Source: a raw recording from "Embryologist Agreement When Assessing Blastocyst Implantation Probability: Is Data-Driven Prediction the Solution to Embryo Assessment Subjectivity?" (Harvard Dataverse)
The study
Embryologists and a model graded such videos for implantation probability, and three embryologists gave Gardner scores. The collection was made to examine how subjective embryo assessment is. There are no treatment or control groups, and this embryo's grade and outcome are not given in the caption.

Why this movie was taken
It is one recording of many, not chosen for what it shows, and may be uneventful. It shows one living human embryo in a round culture microwell of a time-lapse incubator (EmbryoScope-type, inferred). Grey is label-free transmitted light at one focal plane, with no fluorescent marker; the large ring is the well wall. There are 558 frames, about 15 min apart, from 0.6 h to 139.9 h on the instrument's clock (zero inferred to be insemination): frame 100 = 25.4 h, 200 = 50.4 h, 300 = 75.3 h, 400 = 100.3 h, 500 = 125.4 h. The caption says every source frame is kept, but a file check counts only about 279 distinct frames. Pixel size, insemination method and culture conditions are unknown. Corner labels are blanked and images were shrunk from compressed video without registration; abrupt whole-field changes in position, focus or brightness are probably instrumental.

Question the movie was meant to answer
What can be seen of this embryo's development, and when, that an observer could use to grade it?

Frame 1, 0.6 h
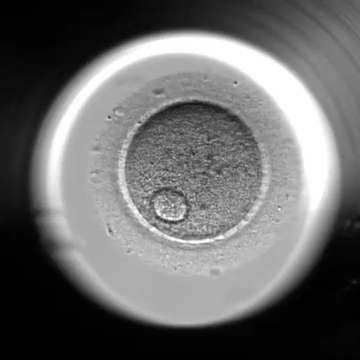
The system is a human egg at the very start of development, a single large cell sealed in its glycoprotein coat, the zona pellucida. A mature egg waits in metaphase II. Sperm entry normally triggers calcium oscillations that release this arrest, so that the egg extrudes a second polar body and builds two pronuclei. The zygote then cleaves without growing, at first on maternal RNA and proteins. Major activation of its own genome usually comes at about the four- to eight-cell stage, before compaction and blastocyst formation. The recording can show whether and when these steps occur, along with cell symmetry and fragmentation, which embryologists use for grading.

At 0.6 h the egg is undivided, with granular cytoplasm nearly filling the zona, the broad, speckled halo, and only a narrow perivitelline space at its rim. No cumulus cells surround it, which suggests it was stripped for sperm injection, though the method is unknown. A sharply outlined, granular round body overlaps the egg near one edge. It is most likely a large first polar body seen face-on, but a vacuole or a retained nucleus is possible; a pronucleus would be very early. Fertilization cannot yet be judged.

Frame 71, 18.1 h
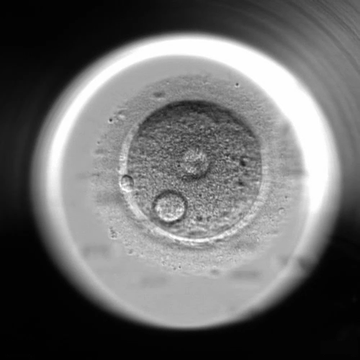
The egg has left its metaphase II arrest and become a zygote. Between 0.6 and 3.6 h a small body appears in the perivitelline space, most likely the second polar body, shed as the egg completes meiosis II. The larger round body persists almost unchanged close to it, which favours a first polar body over a pronucleus or retained nucleus, though a vacuole remains possible.

By 9.4 h two faint pronuclei are visible off-centre, and by 12.4 h they lie close together, clearer and nearer the middle. This pattern is consistent with normal two-pronuclear fertilization. In human zygotes, microtubules from the sperm-derived centrosome and dynein draw the pronuclei together, so they probably do so here, while DNA replicates inside.

At 18.1 h one pronucleus stands out centrally; its partner is probably overlapping or out of focus, since the pair was seen earlier. The zygote remains undivided, with no sign yet of pronuclear breakdown.

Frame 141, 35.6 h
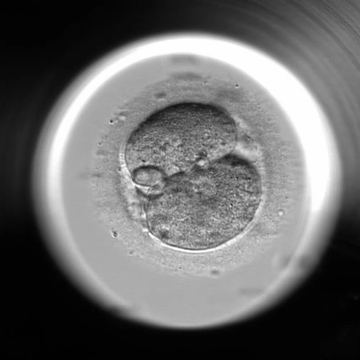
The zygote has completed its first mitosis and is now a two-cell embryo in its second cell cycle. Pronuclear outlines still overlap centrally at 22.9 h and are gone at 23.1 h, leaving uniform cytoplasm, so the nuclear envelopes have broken down for mitosis. A furrow is cutting the egg at 26.6 h and has made two blastomeres by 26.9 h, about 3.5 to 4 h after the envelopes broke down. In other cells an actomyosin ring drives this cut, as it probably does here.

The lower cell's surface beside the cleft puckers for about an hour (27.4 to 28.6 h) before smoothing, and a few small bodies remain nearby, so fragmentation is limited. The blastomeres look roughly equal at this focal plane. Faint, smoother central patches by 32.6 h suggest one re-formed nucleus in each, though the patch in the upper cell is less clear at 35.6 h. Neither cell has divided again, and DNA replication is probably under way.

The large round body outlasts the pronuclei, ruling out a pronucleus. It keeps its old place through 26.6 h, is missing at 26.9 h, and a similar body lies in the cleft from about 28.6 h. A vacuole inside the cytoplasm would be unlikely to end up between cells, so this favours a displaced polar body, though a fragment is possible.

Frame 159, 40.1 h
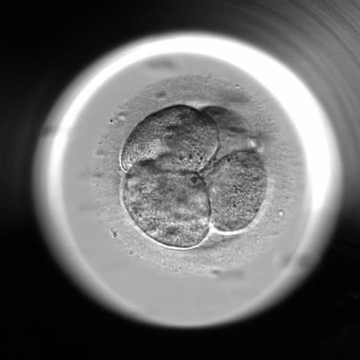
The embryo has completed its second round of cleavage, and both two-cell blastomeres have divided. The smooth patch in the lower blastomere stays visible through 37.1 h, fades over the next hour and is gone by 38.6 h, leaving even, granular cytoplasm. This fits nuclear envelope breakdown and spindle assembly, which probably means DNA replication was already ending around the previous note. The upper nucleus is too indistinct to time.

Both cells remain uncut at 39.4 h. By 39.9 h the upper cell has split into one sharp daughter and one lying deeper, out of focus, while the lower cell is still whole; by 40.1 h the lower cell has divided too. The embryo therefore passes through a three-cell stage of about half an hour or less, a synchrony embryologists generally score favourably. The overlapping layout suggests a tetrahedral packing, which arises when division planes differ in orientation.

The blastomeres in focus look similar in size, with little fragmentation. The presumed polar body stays in its cleft through 39.9 h and is lost from view at 40.1 h, probably pushed aside as the cells rearrange.

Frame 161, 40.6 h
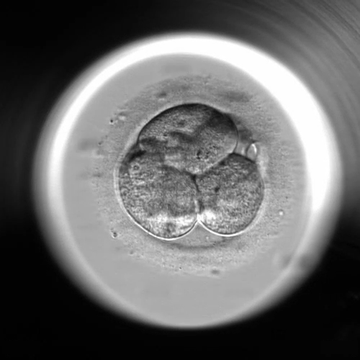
The newly divided blastomeres are settling into a compact four-cell packing, with no further cleavage over this half hour. The cells shift inside the zona while specks in the zona stay put, so this is movement of the cells rather than of the dish. The upper blastomere slides across its out-of-focus neighbour and closes the gap that separated it from the right-hand cell at 40.1 h; by 40.6 h those two share a broad, straight contact. Cells commonly relax and spread against one another after cytokinesis, as cortical tension falls and adhesion, partly through E-cadherin, widens contacts. That probably happens here, within the confining zona. The outlines remain distinct, so this is not compaction.

The overlap lines within the upper cell fit a fourth blastomere lying behind it, supporting the tetrahedral reading, though its full outline is still hidden. A small, clear body at the cell margin could be a polar body or a fragment. Nuclei cannot be identified confidently.

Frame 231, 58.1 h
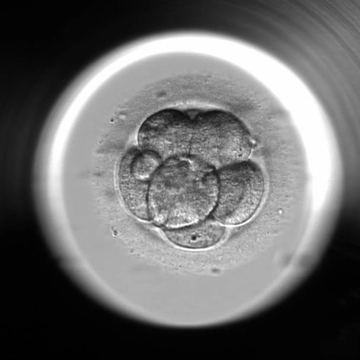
The embryo has completed most, and probably all, of its third cleavage round, going from four cells toward eight. The four-cell packing holds through 52.4 h. The left-hand cell has divided by 53.4 h and the right-hand one by 53.9 h, placing a new daughter in the free space below; by 54.9 h two cells stand where one upper cell was. Six blastomeres can then be outlined. More may lie behind, so eight is likely but not countable in this plane. That gives a cell cycle of roughly 13 to 15 h, and the visible divisions fall within about two hours, so the cells remain fairly synchronous. A dark granule in the right-hand cell later appears in the lowest one, supporting the reading that they are sisters.

By 55.4 h the deep cleft between the upper two cells has narrowed to a thin, straight contact, probably through relaxation and adhesion after cytokinesis. Other outlines stay rounded, so this is not compaction.

A round body comes into view over the left-hand cell by 41.6 h, beside the cleft where the presumed polar body was last seen, and outlasts the divisions, which argues against a nucleus. It is most likely that displaced polar body, though a fragment is possible. Fragmentation remains low. Major genome activation is probably under way, but cannot be seen here.

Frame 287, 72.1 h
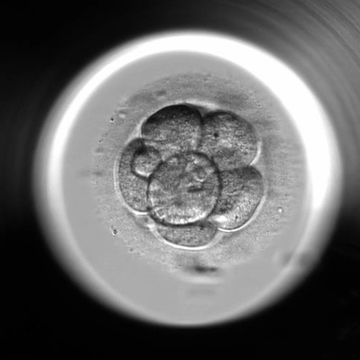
The embryo is in a long interphase at about the eight-cell stage. The same six blastomeres can be followed from 58.1 to 72.1 h with no visible cleavage, though hidden cells could have divided. In other human embryos this cycle is also long, commonly spanning major genome activation and ending near compaction, so a pause here does not imply arrest.

The cells keep adjusting their packing. By 62.9 h the faint contact between the upper two has become a sharp boundary, which then curves into the right-hand cell as that cell settles lower. Cortical tension and adhesion probably drive these slow shifts. The lower cell's granule moves sideways by 62.9 h, showing that its cytoplasm or the whole cell is moving.

Lines sharpening beneath the central cell's outline from 65.1 h are probably edges of hidden cells or small fragments. Individual outlines stay rounded and distinct, so compaction has not begun. A day-3 observer would see fairly even cells and little fragmentation, but could not confirm eight in this plane.

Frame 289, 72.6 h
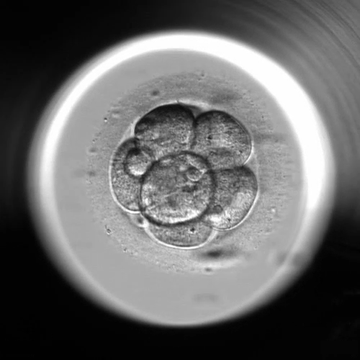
The embryo remains in its long interphase at about the eight-cell stage, with no biological change over this half hour. The same six blastomeres keep their outlines and neighbours, and none rounds up or forms a furrow. The well, zona and cells shift together, so this is movement of the dish, not cell rearrangement.

The lowest cell's granule, a small body between that cell and the left-hand one, and a small ring near the edge of the right-hand cell all sharpen by 72.6 h. Zona specks change focus too, so these are probably existing structures brought into the plane rather than new fragments. The ring could be a vacuole or a small fragment, and it cannot be called a nucleus.

Contacts have not flattened further, so compaction has still not visibly begun. Transcription, DNA replication and the build-up of adhesion proteins may be continuing inside these cells, but none of them can be seen here.

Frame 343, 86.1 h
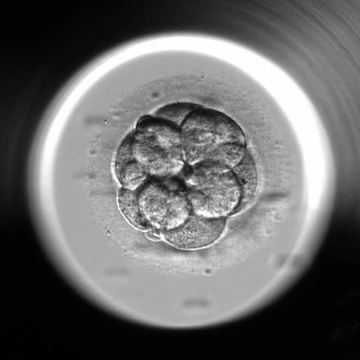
The embryo has left its long eight-cell-stage interphase and begun its fourth cleavage round. The same six blastomeres stay recognizable through 79.4 h, so the pause lasted roughly a day and was not arrest. By 81.6 h the left-hand cell shows extra outlines and probably has divided, while a dark notch crosses the central cell. By 83.9 h two smaller, rounded cells occupy the central cell's place, most likely its daughters.

By 86.1 h about nine or ten cell outlines can be made out, some of them overlapping. Some of these may be previously hidden cells brought into view, as the upper cells have also shifted. The embryo has probably passed eight cells, but an exact count is impossible.

Four front cells now surround a dark central gap, and their clefts are deep, so compaction remains absent. Mitotic rounding probably loosened contacts temporarily, before adhesion and cortical contractility can draw the cells together. A small body persists at the lower-left margin, and fragmentation still appears limited.

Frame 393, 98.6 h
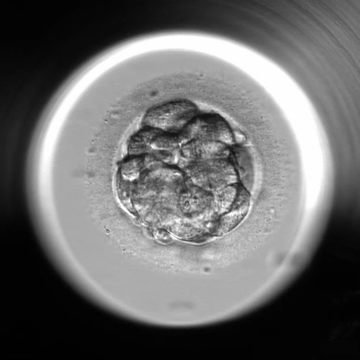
The embryo has continued its fourth cleavage round and is now beginning to compact. Between 86.1 and 90.4 h the lowest cell gives way to a smaller, rounded one, and new boundaries cross the lower-right cell, so both have probably divided. The cells then rearrange while keeping rounded outlines through about 96.6 h. A large cell on the right at 94.4 h may have moved into focus or not yet divided, so cell sizes now look uneven and the count is uncertain.

By 98.6 h the central gap has closed and the lower cells' outlines blend into a continuous mass, while the upper cells stay lobed with deep clefts. Compaction is therefore early and partial. In human embryos actomyosin contractility largely drives this step, with E-cadherin holding the widening contacts, as probably happens here.

Several small bodies lie at the margin. The granular sphere on the left is the same round body that has sat over the left-hand cell since the four-cell stage, so it is most likely the displaced polar body rather than a new fragment or a blastomere. The smaller ones, more numerous from about 94 h, are probably fragments, so fragmentation looks somewhat greater than before.

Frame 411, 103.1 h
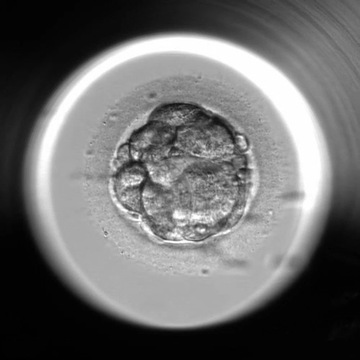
The embryo is deepening its compaction into a morula, though unevenly. The boundaries that divided the lower cells at 98.6 h fade by about 100.9 h, leaving one broad granular mass. The upper-right region takes on a single smooth outline and meets this mass along a nearly straight contact. By 103.1 h the clefts among the upper cells are shallower and the free space on the right has largely filled. Cortical contractility and adhesion probably continue to pull the cells together.

A large, rounded domain stands out in the lower mass from 101.6 h, while the lower-right cell thins into a rim against the zona. This could be outer cells spreading over inner ones, or the first fluid accumulating as ion transport draws in water. Its granular texture and the unthinned zona leave cavitation unproven.

Rounded bodies on the left stay behind a deep cleft, and small ones persist on the right. The granular sphere among those on the left is most likely the displaced polar body, which would not be expected to join the morula; the others may be fragments or excluded blastomeres. Compaction is incomplete in any case, since the upper cells are still lobed, a feature a grader would note.

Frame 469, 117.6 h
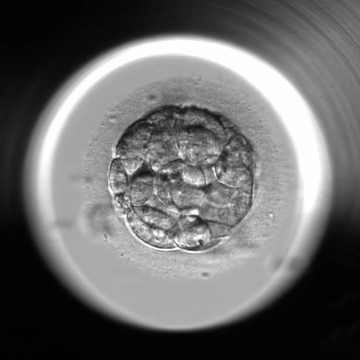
The embryo compacts, partly reopens, compacts again, then reorganizes into many smaller cells and may be starting to cavitate. By 105.6 h blastomere outlines have merged into one granular mass; the straight contact of 103.1 h has faded and the large rounded domain has lost its edge, so that domain was probably a cell rather than early fluid. From about 108.4 h one lower-right cell rounds up and bulges out behind a deep cleft, most distinct at 109.1 to 109.4 h, then spreads back into the mass by about 110 h. Rounding for mitosis is likely, though no furrow is seen; temporary decompaction is common in human morulae (PMC9883889). A notch stays on the right margin to about 113 h, while the rest looks compact.

Sharp boundaries return from about 114 h, and by 117.6 h they outline many smaller, polygonal cells, so further cleavage has probably occurred. The cells now line the zona in a smoother contour, with small pockets between them. In other embryos, outer cells seal with tight junctions and pump sodium, drawing water into microlumens that later merge. That is probable here, but partial decompaction or vacuoles could look similar. No single blastocoel is present, and the zona has not clearly thinned.

Bodies along the left margin still look excluded; the granular sphere, probably the polar body, flattens against the zona from about 111 h. The small right-hand bodies are no longer distinct.

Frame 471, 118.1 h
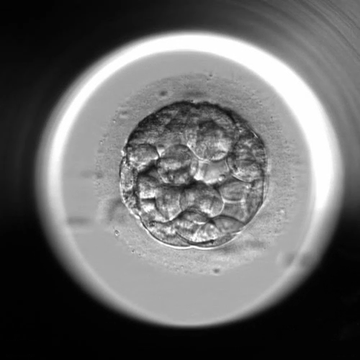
The embryo is probably starting to cavitate, with fluid collecting between its inner cells while its outer boundary holds. The small clear pocket beneath the large upper cell widens by 117.9 h. By 118.1 h it is a smooth, pale space edged by the curved surfaces of the cells around it, and several inner cells that looked polygonal now bulge as rounded lobes with dark gaps between them. In mouse embryos, pumped fluid forces cell contacts apart and microlumens then merge into one cavity, so similar pressure may be at work here (PMC8445475). Rounding for division, partial decompaction, a smooth or vacuolated cell, or a small focus change could contribute.

The whole embryo moves with the well, but the inner cells also change position relative to one another. The embryo's diameter rises by only about 1% and zona thickness does not visibly change, so expansion has not clearly begun. Bodies at the left margin remain excluded. A grader would call this at most an early, cavitating blastocyst, with no inner cell mass yet distinguishable.

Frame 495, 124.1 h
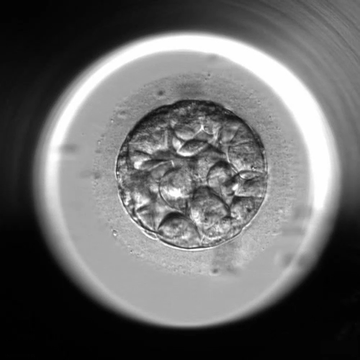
The embryo is probably cavitating in fits and starts, filling several small spaces without yet holding one blastocoel. The pale pocket becomes wide and angular at 119.1 h, clear gaps then separate rounded inner cells through 121.4 h, and the embryo's diameter rises by roughly 2 to 3%. Between 121.4 and 121.6 h nearly all the gaps vanish at once. The diameter falls about 4%, roughly a tenth of the volume if spherical, and the cells crowd into a granular mass whose outline flattens and pulls away from the zona in places. A few gaps reappear at 122.1 h and close again, and a notch marks the contour around 123.1 h. By 124.1 h the contour is smooth, pale gaps lie among bulging cells, and the embryo is back to its size before the loss.

A sudden shrinkage with loss of the spaces fits a small collapse: outer cells pump ions and water follows, but seals may fail when pressure rises or cells round up to divide. A whole-embryo contraction could squeeze fluid out in the same way. Rotation through the focal plane would not by itself make the embryo smaller, though it may change which inner cells are seen.

The zona has not clearly thinned, and neither inner cell mass nor a continuous trophectoderm can be graded. Marginal bodies on the left persist to 123.1 h, then become indistinct.

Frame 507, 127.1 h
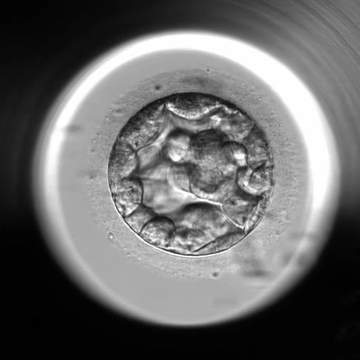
The embryo has become a blastocyst: fluid that had been scattered in small pockets now fills one main blastocoel, and this time the cavity holds. From 124.6 h gaps open on the left between the inner cells and the outer layer. By 125.6 h they join into a continuous space, which then extends around the upper side by 127.1 h. This steady growth supports cavitation over decompaction or vacuoles. Sodium pumping with sealed tight junctions probably drives it.

The embryo's diameter has grown by nearly a tenth, roughly a 30% gain in volume if it is spherical, and the zona appears slightly thinner, so expansion has begun.

The inner cells, separate and rounded at 125.1 h, gather into one clump whose outlines largely blend by 127.1 h. This is probably the inner cell mass, held together by adhesion, though its attachment to the wall is unclear. The outer cells form a nearly continuous trophectoderm, but remain thick and bulge inward, not yet stretched flat. A grader could now begin scoring both lineages.

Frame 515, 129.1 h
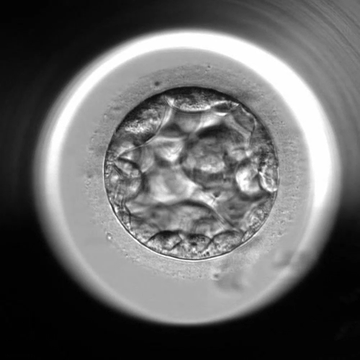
The blastocyst is expanding steadily, and its blastocoel holds without collapse. The embryo's diameter grows by about 5 to 6% in two hours, roughly 17% in volume if it is spherical, while the zona becomes thinner. Its inner surface moves outward more than its outer edge, as expected if fluid pressure is stretching the coat. Continued ion pumping across a sealed trophectoderm probably supplies that pressure.

The wall is also gaining cells. On the left, a trophectoderm cell rounds up by 127.9 h; a boundary crosses it at 128.1 h, and two flatter, less distinct profiles remain by 128.9 h. This is most likely a division, although an overlapping neighbour is possible. Along the lower wall, cells become a row of low domes, so the epithelium is starting to flatten but remains thick.

The presumed inner cell mass stays on the right but loses its lobed outline. It may be tightening or attaching to the wall, or drifting out of focus, so its grade is still uncertain. Thin lines crossing the cavity are probably edges of trophectoderm cells above or below the plane; cytoplasmic strands are possible.

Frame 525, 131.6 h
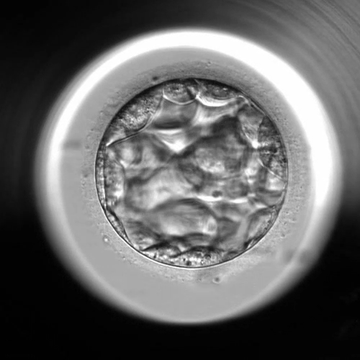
The blastocyst is speeding up its expansion, with no collapse. Its diameter grows about 10% in 2.5 h, roughly a third more volume if it is spherical, and the zona thins further. The trophectoderm must therefore be holding a good seal while continued ion transport probably draws water in.

The wall responds by stretching and apparently adding cells. On the left, the bulging cells flatten into a thin layer, whereas the granular cell above them stays thick, so thinning is uneven. At the top, a single long profile persists through 130.9 h, then two domes separated by a cleft appear by 131.1 h. This is most likely a division, although an overlapping neighbour could have come into focus.

The presumed inner cell mass stays toward the right. Its outline becomes lobed at 130.4 to 131.1 h, then blends again by 131.6 h, suggesting cells shifting within an adhesive clump. Below it, a cell that was angular at 129.6 h is a single rounded profile by 130.1 h; two rounded profiles lie side by side at 130.4 to 130.6 h, then settle into one broad angular patch by 131.1 h. Rounding, pairing and re-spreading in that order suggest another division, though the second profile could be a neighbour moving into the plane.

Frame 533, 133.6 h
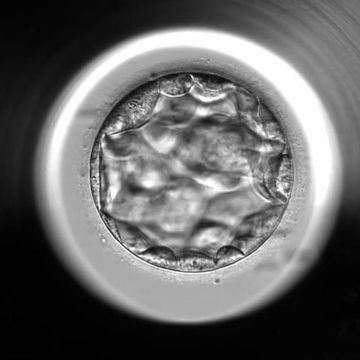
The blastocyst keeps expanding without collapse, though a little more slowly. Its diameter grows about 5% in 2 h, roughly 16% in volume if spherical, and the zona thins further. Trophectoderm seals are therefore holding while ion pumping probably continues to draw in water.

The wall stretches and remodels unevenly. On the left it is now a thin layer with a nearly straight inner edge, whereas the granular upper-left cell stays thick. Cells on the right bulge as domes at 132.1 to 132.6 h, then become angular, drawn between pointed corners, as expected where junctions anchor a wall under tension.

A broad oval profile in the lower cavity persists to 132.9 h; at 133.4 h a small, sharp sphere lies there, blurring by 133.6 h as a new dome appears on the adjacent wall. A trophectoderm cell probably rounded up for mitosis, but a loose fragment or cell drifting through focus is possible, and no furrow is visible.

The presumed inner cell mass looks broader and less distinct, so it may be spreading or leaving focus, and its grade remains uncertain.

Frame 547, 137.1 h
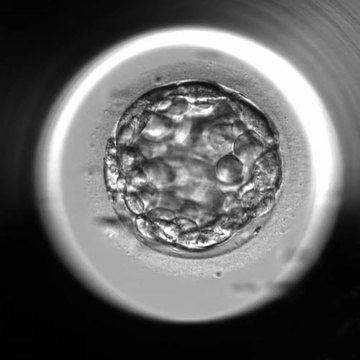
The blastocyst has stopped expanding and loses cavity fluid in abrupt steps, ending in a partial collapse. Its diameter falls about 7% between 133.6 and 133.9 h, roughly a fifth of its volume if spherical, and its outline turns uneven. It partly refills, drops about 3% again by 134.9 h, refills and holds from 135.6 to 136.9 h, then undergoes its largest loss by 137.1 h. Embryo volume is then roughly 40 to 45% below the 133.6 h level. The zona shrinks and thickens too, as an elastic coat would when relieved of pressure, but the trophectoderm shrinks further and leaves a clear gap along its lower side.

Losses within 15 minutes, each followed by refilling or a steady spell, point to brief trophectoderm leaks, perhaps where tension or dividing cells weakened junctions, or to contraction. Cells on the left round up from 135.9 h, before the largest drop but after the first two, so that rounding did not start the losses. By 137.1 h the stretched wall has recoiled into thicker, bulging cells around a smaller cavity. Collapse in human blastocysts is usually followed by re-expansion, though its mechanism is unclear; most studies count only losses of at least 50% (PMC10546075).

Smooth round bodies now bulge into the cavity, but may be recoiled cells or fragments. Granular material remains against the left zona; it could be the earlier excluded bodies, and hatching is unproven. The inner cell mass is hard to grade.

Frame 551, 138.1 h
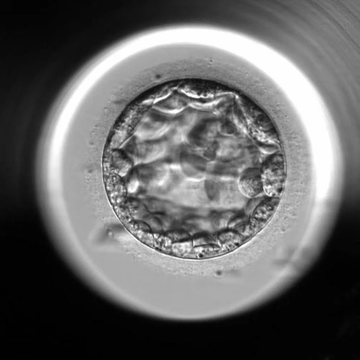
The blastocyst is already re-inflating, so the collapse was transient and the trophectoderm has regained enough of a seal to hold fluid. The gap beneath its lower wall shrinks by 137.4 h and is essentially closed by 137.6 h. Over the hour the trophectoderm's diameter grows roughly 8 to 9%, or about a quarter to a third more volume if spherical, while the zona widens only 2 to 3%. Fluid therefore first refilled the space inside the zona and is now beginning to stretch it again. Ion pumping with water following is the likely driver.

The upper wall cells are drawn back into angular profiles with straight inner edges, while two left-hand cells stay rounded. The granular material on the left is pressed flush against a smooth zona, so hatching is not supported.

Spherical bodies in the cavity shift between frames, favouring loose or weakly attached cells or fragments, although identities cannot be tracked confidently. The inner cell mass remains hard to grade; a blurred patch at upper right is only a candidate.

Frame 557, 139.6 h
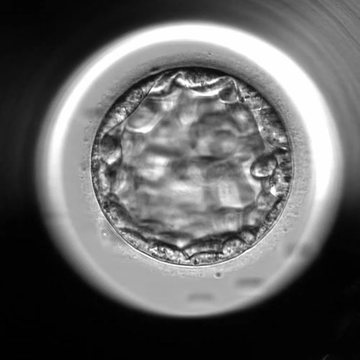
The blastocyst has continued re-expanding without another collapse, and by these estimates it is back to about its pre-collapse volume. Its diameter grows steadily by roughly 10% in 1.5 h, nearly a third more volume if spherical, while the zona is stretched thinner. That is faster than the earlier expansion, so the trophectoderm seal has recovered well and ion-driven water entry probably continues.

Tension is remodelling the wall again: the crowded domes along the lower side spread into longer, flatter arcs meeting at pointed junctions, and the left-hand cells flatten, though one still bulges. The round body on the right stays beside the wall, now smaller in profile, so it may be an attached cell or fragment. Dark bodies in the cavity keep shifting, consistent with loose material.

The blurred mass at upper right persists, modestly strengthening it as an inner cell mass candidate. A grader would see an expanded, unhatched blastocyst with many trophectoderm cells, but could not grade the inner cell mass confidently in this plane.

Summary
A human embryo divides without growing, then makes its outer cells a sealed, fluid-pumping epithelium. Here the egg probably shed a second polar body by 3.6 h, showed two pronuclei by 9.4 h and lost them by 23.1 h. It was two cells by 26.9 h, three at 39.9 h and probably four by 40.1 h. A third cleavage round, seen from about 53 to 55 h, gave about eight cells, followed by a pause of about a day in the visible cells. A fourth round began around 81 h. Compaction, probably driven by contractility and adhesion, began by 98.6 h and was nearly complete by 112.9 h, with a brief reopening around 109 h as one cell rounded up. Fluid pockets probably formed from about 118 h, emptied suddenly by 121.6 h and refilled, until one main blastocoel held by 127.1 h. The trophectoderm then stretched and the zona thinned until 133.6 h. Volume fell in abrupt steps, at 133.9, 134.9 and 137.1 h, to roughly 40 to 45% below its peak, yet the embryo had re-expanded to about its earlier size by 139.6 h, so the wall had resealed. Ion pumping is inferred, not seen.

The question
The movie answers this partly. An observer can time pronuclear loss (22.9 to 23.1 h), the first two cleavages (26.6 to 26.9 h; 39.9 and 40.1 h), compaction (98.6 to 112.9 h), cavity formation (124.6 to 127.1 h), expansion (129.1 to 133.6 h) and collapse with recovery (133.9 to 139.6 h). That collapse is below the 50% volume loss most studies require but above the 20% used in one; across studies collapse goes with lower euploidy and pregnancy rates (PMC10546075). Early cells look fairly even, with limited fragmentation. At 139.6 h the embryo is an expanded, unhatched blastocyst, probably Gardner expansion stage 4, with a many-celled but unevenly thick trophectoderm. One focal plane hides cells, so eight cannot be counted, and the blurred upper-right mass is only a candidate inner cell mass that cannot be graded confidently. Implantation potential and ploidy cannot be read from this movie.

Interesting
First, the round body at 0.6 h is about a quarter of the egg's width. If it is the first polar body, the meiotic spindle may have sat unusually deep, giving a less asymmetric division, or the body may simply be flattened against the egg. It keeps its place until the first furrow and a similar body then lies between the cells, which argues against a vacuole. Confidence is moderate. Focal stacks and DNA staining of similar donated eggs would test it.

Second, what stayed outside the compacting mass (103.1 to 123.1 h) is not all embryo cells. The granular sphere at the left margin can be followed back to the four-cell stage, so it is most likely that polar body, still present on day 5. The smaller bodies may be fragments or excluded blastomeres, and any link to the bodies later shifting in the cavity is unknown. Nuclear labelling, lineage tracing and single-cell sequencing could distinguish these.

Third, fluid was lost in sudden steps, each within about 15 minutes, first on a small scale at 121.6 h and then three times from 133.9 h. This suggests that seals fail briefly and recover. Left-wall cells rounded up from 135.9 h, before only the last and largest drop, so division there cannot explain the earlier ones. Re-expansion outpaced earlier growth, perhaps because a pre-stretched zona resists refilling less. The timing is clear but causation is weak. Imaging junctions, chromosomes and a leaking dextran tracer, with zona stiffness measurements, would test these ideas.

